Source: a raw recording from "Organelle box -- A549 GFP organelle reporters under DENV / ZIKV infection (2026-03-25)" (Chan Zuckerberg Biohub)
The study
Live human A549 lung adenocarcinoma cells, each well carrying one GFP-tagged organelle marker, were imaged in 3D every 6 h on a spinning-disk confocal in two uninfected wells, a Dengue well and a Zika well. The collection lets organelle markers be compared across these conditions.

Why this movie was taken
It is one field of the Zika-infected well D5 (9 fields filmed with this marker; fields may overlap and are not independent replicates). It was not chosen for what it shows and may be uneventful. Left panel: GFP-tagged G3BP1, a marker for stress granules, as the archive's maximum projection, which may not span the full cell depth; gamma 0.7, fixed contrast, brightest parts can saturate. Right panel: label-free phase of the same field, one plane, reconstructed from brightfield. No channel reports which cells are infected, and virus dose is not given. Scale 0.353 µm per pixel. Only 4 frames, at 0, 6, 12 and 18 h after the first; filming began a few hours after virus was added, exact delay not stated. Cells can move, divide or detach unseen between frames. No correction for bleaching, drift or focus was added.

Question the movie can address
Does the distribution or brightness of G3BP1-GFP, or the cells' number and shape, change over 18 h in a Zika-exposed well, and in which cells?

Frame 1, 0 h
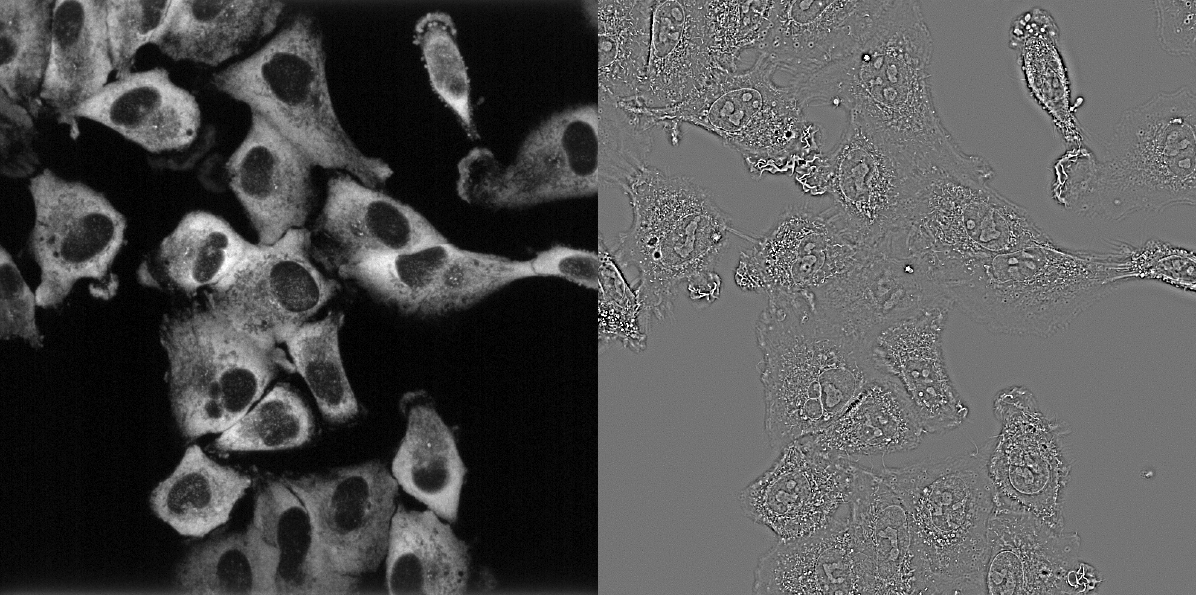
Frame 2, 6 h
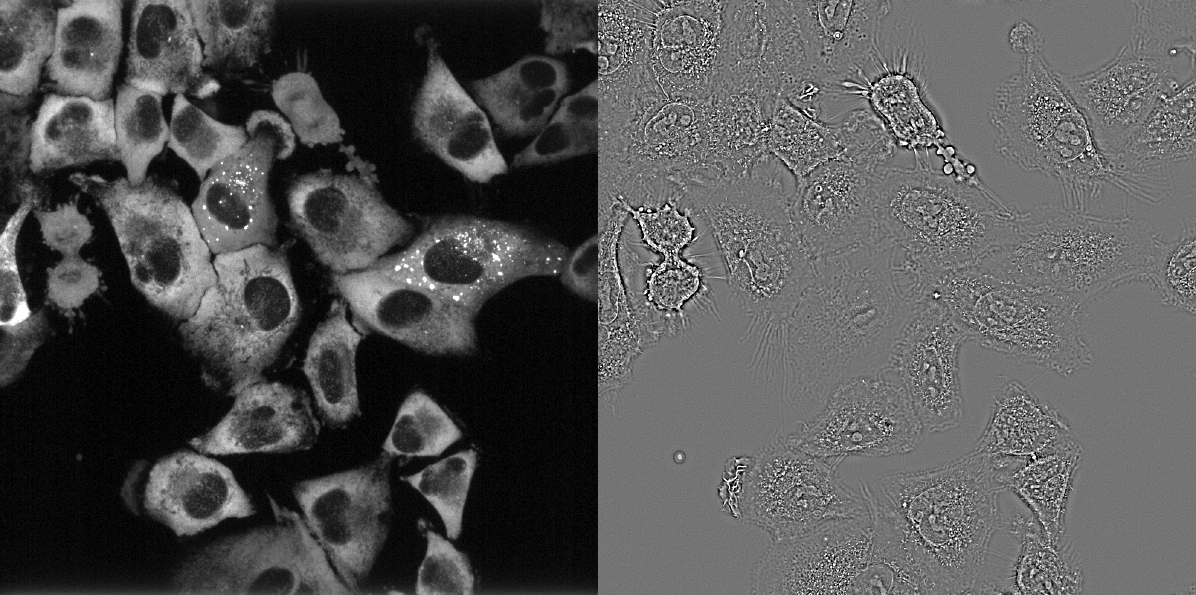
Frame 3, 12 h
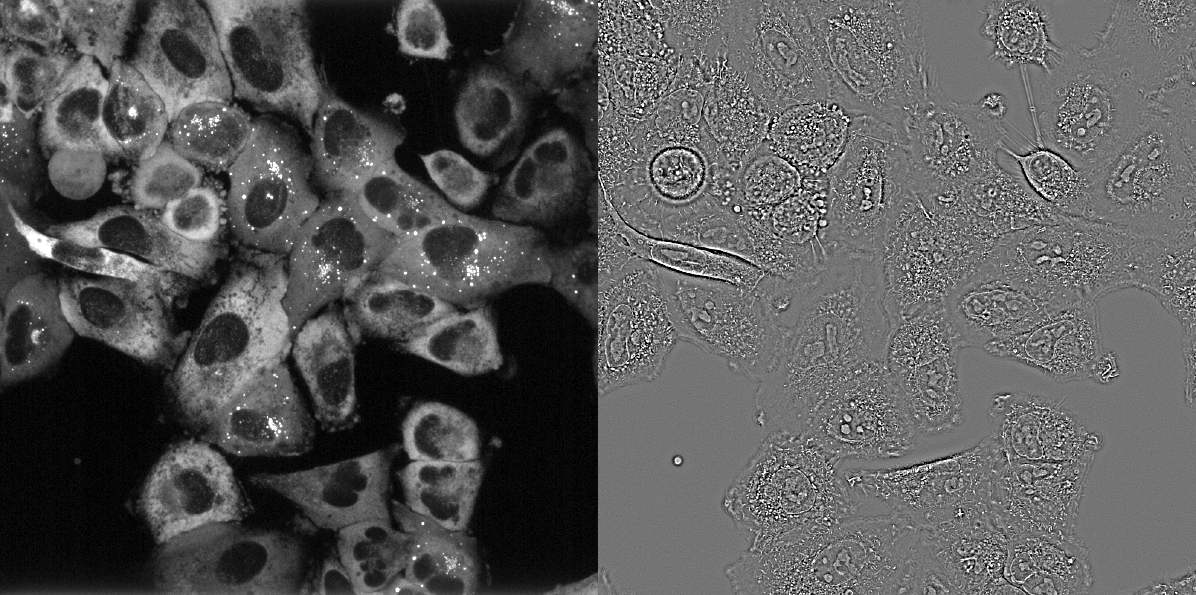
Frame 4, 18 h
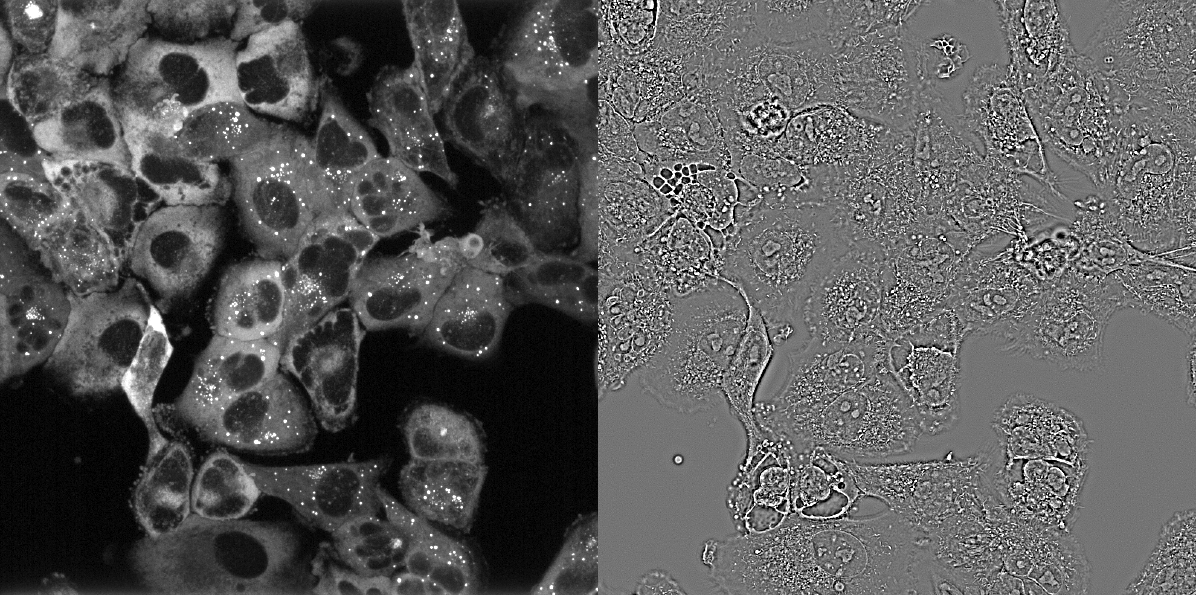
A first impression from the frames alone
Heavily vacuolated cells mostly lack G3BP1 foci, suggesting a second outcome rather than a later stage of condensation. At 18 h a few cells are packed with large G3BP1-free vacuoles, also outlined in phase, yet mostly keep a diffuse, fairly bright G3BP1 pool. The narrow cell can be followed back and was diffuse at 6 and 12 h. It is known that Zika can swell the ER into vacuoles and that flaviviruses can restrain stress granule assembly. Inference: these cells may be advanced infections in which condensation is blocked, while foci mark cells that sensed RNA successfully. A transient granule stage between frames, or vacuolation from unrelated stress, is possible.

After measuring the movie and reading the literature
Vacuole-filled cells in Zika well rarely have granules
In four fields of one Zika-exposed well at 18 h, 2 of 23 cell outlines with large vacuoles had five or more bright G3BP1 granules, against 63 of 127 outlines without such vacuoles; why is untested.

What cannot be settled comes first. There is no viral, ER or stress stain, no challenge with arsenite, and only one frame every 6 h. Whether the vacuolated cells are infected, and whether their G3BP1 is blocked from condensing or was never triggered, is untested.

What is seen is a contrast between two kinds of altered cell at 18 h. One carries many bright G3BP1 foci in a smooth cytoplasm. The other is swollen with smooth compartments that exclude G3BP1 and have sharp walls in phase. In the main field the four vacuolated cells had 1, 0, 0 and 0 strong foci; 17 of 32 other cells had at least five. Over four fields of this one well the count is 2 of 23 against 63 of 127. It survives a stricter list (1 of 14), dropping any field, and counting compact clumps as foci (5 of 23 against 67 of 127). But only one field is significant alone, one shows no difference, and half of the other outlines also lack foci. Outlines were drawn by hand and unblinded. Full-strength synthetic foci were always recovered in vacuolated cells, half-strength ones mostly not, and the projection may omit depth in swollen cells. The pool is not brighter in vacuolated cells (0.213, 0.215, 0.205).

Are these alternatives or successive stages? Six of the 23 could be followed back by eye, and none showed granules at 12 h; only the narrow cell was measured. Three focus-bearing ZIKV_0 cells kept foci from 12 to 18 h without large vacuoles. Against this, five vacuolated outlines have foci or a clump, and some ZIKV_1 cells went from haze to a bright clump. I put separate outcomes at about 50%, an active block at about 25%.

No such vacuolated cells were seen by eye in one uninfected and one Dengue field. Zika is known to cause paraptosis-like vacuolation, to inhibit stress granules, and to associate with G3BP1 at envelope and replication sites. Foci may not mark infection either, since bystander granules exist with another virus (abstract only).

The archive reports none of this. The nearest opened paper, PMC5531678, shows that Zika-infected cells can lack granules; what is left as new is only the cell-by-cell relation between vacuoles and foci, which six searches did not find, with two key papers unopened. I score it a new case of a known kind.

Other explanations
1. Granules form and dissolve between frames, vacuoles come later: about 25%. For: 6 h gaps, 17/23 outlines untraced. Against: 6/6 traced outlines without granules at 12 h; 3 focus cells kept foci to 18 h.
2. Order varies, and vacuolated or haze-bearing cells condense later: about 20%. For: foci or clump in 5/23; haze then clump in some ZIKV_1 cells. Movie ends at 18 h, so untested.
3. Display or projection artefact hides foci: about 5%. Full-strength synthetic foci recovered 141/141, but half-strength 39/139, and foci outside the projected depth would be lost.
4. Stress or dying unrelated to virus: about 10%. Against: not seen in the single uninfected field viewed.
5. Dark compartments are lobed nuclei: true of many round lobes, controls included; does not fit the smooth phase-walled peripheral ones.
Rivals overlap, so figures need not sum to one.

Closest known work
Nearest opened: PMC5531678 (passages). Vero cells: Zika infection alone gave 0% granule-positive cells and blocked arsenite granules (21.6% vs 81.4%). Same: Zika-infected cells can lack granules. Differs: fixed cells, TIAR/eIF4G, no vacuole count in passages seen; here half of the non-vacuolated outlines have foci, though infection is unknown.
PMC6613768 (passages opened): fewer granules in infected Huh7; G3BP1 colocalises with envelope and is in replication complexes. Compatible with the haze; no vacuole/granule cross-tabulation in passages seen.
PMC7508361 (passages opened): Zika paraptosis-like vacuolation in myoblasts; cites Monel et al. 2017 (PMC5470047, not opened) for massive vacuolation. No G3BP1 in passages seen.
PMC10653888 (abstract a check, keyword passages): PKR-dependent eIF2alpha phosphorylation peaks at 24 h in DENV/ZIKV; cites Hou et al. 2017 (PMC5533573, not opened), which used A549 according to PMC6613768.
PMC8976915 (abstract only): bystander cells form granule-like bodies in calicivirus infection, so foci need not mark infection.
Left as new: only the cell-by-cell relation of vacuoles to G3BP1 foci in live cells.

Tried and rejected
Low spot thresholds (0.035-0.06) rejected: hundreds of noise points in uninfected cells. Dark GFP lobes as vacuole definition rejected: lobed nuclei look the same in controls. Brighter diffuse pool in vacuolated cells: not found. Bleaching: median foreground fell 0.255 to 0.205 in main, 0.208 to 0.201 in control, too small to hide saturated foci. Projection and excerpting: GFP is a maximum projection that may omit depth, and was downsized with gamma; small or dim foci, or foci above or below the projected planes in swollen cells, could be lost. This could weaken or exaggerate the contrast; raw stacks were not available. No automatic segmentation; control and Dengue vacuoles judged by eye only. Five other movies opened; other ZIKV fields and well B5 unchecked.

